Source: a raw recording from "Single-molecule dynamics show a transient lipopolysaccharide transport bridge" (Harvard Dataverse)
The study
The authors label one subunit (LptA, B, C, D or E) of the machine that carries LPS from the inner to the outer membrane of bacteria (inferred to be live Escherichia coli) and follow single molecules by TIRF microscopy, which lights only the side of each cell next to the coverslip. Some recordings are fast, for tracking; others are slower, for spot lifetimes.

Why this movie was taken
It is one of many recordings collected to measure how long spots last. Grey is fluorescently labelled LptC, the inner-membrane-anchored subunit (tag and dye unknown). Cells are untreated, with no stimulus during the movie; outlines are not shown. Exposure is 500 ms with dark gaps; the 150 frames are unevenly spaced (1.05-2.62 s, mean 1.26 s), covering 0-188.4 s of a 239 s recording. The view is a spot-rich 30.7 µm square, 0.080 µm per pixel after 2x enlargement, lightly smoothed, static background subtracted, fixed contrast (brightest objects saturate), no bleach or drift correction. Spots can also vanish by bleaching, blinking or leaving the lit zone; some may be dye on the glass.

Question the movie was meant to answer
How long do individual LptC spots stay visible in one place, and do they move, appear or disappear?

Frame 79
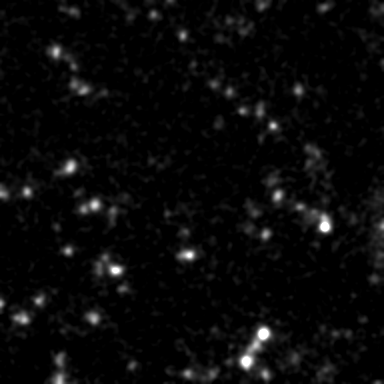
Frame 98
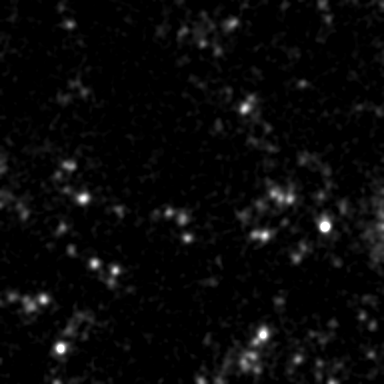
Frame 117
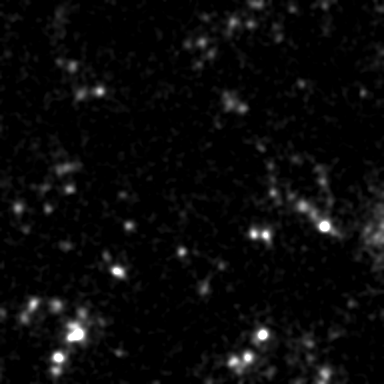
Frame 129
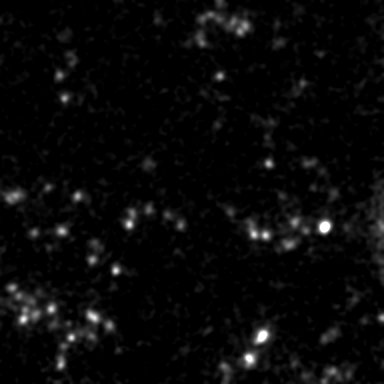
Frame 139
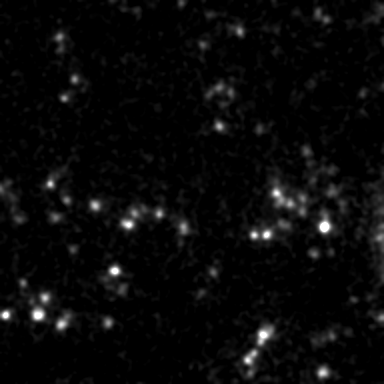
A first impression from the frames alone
The saturated LptC signal splits into two spots at positions already occupied before it formed. Seen: at 118 s two LptC spots lie side by side, a little under 1 µm apart. The saturated signal of 134-144 s is centred between those positions. At 156 s the remnant is again two spots at nearly the same places, and the left one is still visible at 161-162 s. Single spots also lie near one or other position earlier (5, 32, 43 and 80 s). Known: in E. coli work, LptD/E in the outer membrane is much less mobile than inner-membrane proteins. Inference: the signal may be repeated or multiple filling of two lasting capture sites, not a new assembly that falls apart at random. Crowding makes chance coincidence a serious rival.

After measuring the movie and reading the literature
Bright signal did not reuse earlier spot places
In one bacterium, a bright patch of the protein LptC was best described as one stationary spot joined by a second about half a micrometre away, and measured positions give no support for the idea that both places were lasting docking sites used by a similar-looking pair half a minute earlier.

LptC anchors the bridge that carries lipopolysaccharide to the outer membrane. If stationary molecules are docked, a pair returning to two places would hint at lasting docking sites. This is one event in one cell, and three limits come first. Independence of the two stationary sources was not shown; saturation prevents counting molecules; and no second label tests docking.

The appearance is real: two spots in frame 94, a saturated signal from frame 107, two spots in frames 124-126. The sameness of place is not supported. The pairs differ by about 110 nm left and 180 nm right, against 16-32 nm median error for injected pairs. Fixed objects shift by up to 80 nm without a common direction, so the left difference alone is weak. More telling, the right spot of frame 124 was not at rest: it moves by several pixels in frames 123-126. The pair that did rest inside the signal is 0.53 µm apart, against 0.82 µm in frame 94.

Nor does the signal split at its end. Frames 108-111 look like one compact source (two preferred in 0 of 4); in frames 112-123 two sources are preferred in 8 of 12, against 95% for injected pairs and 15-32% for injected single emitters. The left source then stays put in 6 of 6 frames, 124-129. So a second source joined the first and outlasted it. Smoothing and saturation merged them and made the ending look like a split.

Across the rest of the movie each place has three visits within 1.5 px, against a mean of three elsewhere in this cell. Six extra visits would be seen in 81% of trials, four in only 44%, so rare re-use remains possible.

Evidence against my reading: the frame 94/124 match is the only one of 19 comparisons so close, and 1.6% in simulation; the frame-124 right place has a mild excess of visits (9 against 5.0); and independent placement predicts 0.1-0.4 such close, long-lived pairs per movie, so a shared local cause is not excluded. My earlier co-residence test could not see pairs this close and is withdrawn.

The best reading, about 65%, is two sources resting near each other for about 20 s, plus passers-by. Docking is inferred from the study's subject; the source paper could not be opened. The nearest paper opened, PMC11912417, reports LptD islands, so zones remain conceivable. Nothing new is established.

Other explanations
1) Local multi-molecule assembly or shared zone (two or more LptC stopping together for a common reason). For: saturation, near-simultaneous start, 0.1-0.4 expected by chance. Against: separate endings, 0.53 µm spacing. Not excluded. About 20%.
2) Two lasting point sites, refilled (first reader). For: pair match 1 of 19 and 1.6% simulated; frames 94 and 124 have nearly equal separation (10.2, 9.7 px), so the relative vectors differ by only about 1.2 px. Against: the fixed objects do not supply the common shift needed, the right spot of frame 124 was moving, the resting pair is 6.6-6.8 px apart, occupancy at chance. Power is low below six re-visits. About 8%.
3) Dye or debris on glass. Fixed places fit; the position inside the cell strip and a moving right spot do not. About 5%.
4) Drift or focus false offsets. Anchors shift up to 1.0 px, without a common direction. About 2%; it could explain the left offset only.

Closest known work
Nearest opened: PMC11912417 (passages). Same: E. coli LptD forms randomly distributed islands in an immobile outer membrane, which makes lasting sites plausible. Differs: no LptC tracking or re-visits in the passages read.
PMC5147803 (passages). Same: single-molecule tracking of an inner-membrane and an outer-membrane partner (TonB, FepA), both confined. Differs: other system, no site refilling in the passages read.
PMC12498426 (passages): LPS-modulated transient bridge-domain interactions in vitro. PMC11458178 (passages): cites the source. PMC13742822: abstract-length text only.
PMC10842706 (source): tried, not openable.
What is left as new: nothing established; site re-use is not supported here.

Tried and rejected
- The shuffled co-residence test is withdrawn as evidence: it missed this very pair and is blind below about 8-10 px.
- A check duplicated saturated peaks; replaced in a check. A check's event linker crashed; replaced in a check.
- A check's two-emitter fits fail in frames 110, 118-120 and 122; its pooled SDs are not used.
- One-versus-two test: two not preferred in frames 116, 119, 120, 121 of 112-123; false-positive rate 15-32%. It prefers two in frame 107, and in 104-106 with the main spot at about (74,337). It treats blurred or crossing molecules as emitters.
- Movie-wide recurrence excess (1.1-1.2 fold with 1 px jitter, 1.4-1.7 fold within 1.5 px with 2 px jitter) falls slowly with distance and is similar in three movies. Narrow cells explain it at least partly; weak fixed-site re-use is not excluded.
- Nine hits lie within 2 px of the frame-124 right place (null mean 5.0; 10% of points score as high): a mild excess against my reading.
- Processing: 8-bit saturation and smoothing merge sources 0.5 µm apart, creating the look of one signal that later splits. 2x enlargement and the 150-frame excerpt do not create the offsets. The first reader's stills skipped frames, hiding that the frame-94 pair lasts one frame and that the late right spot moves.

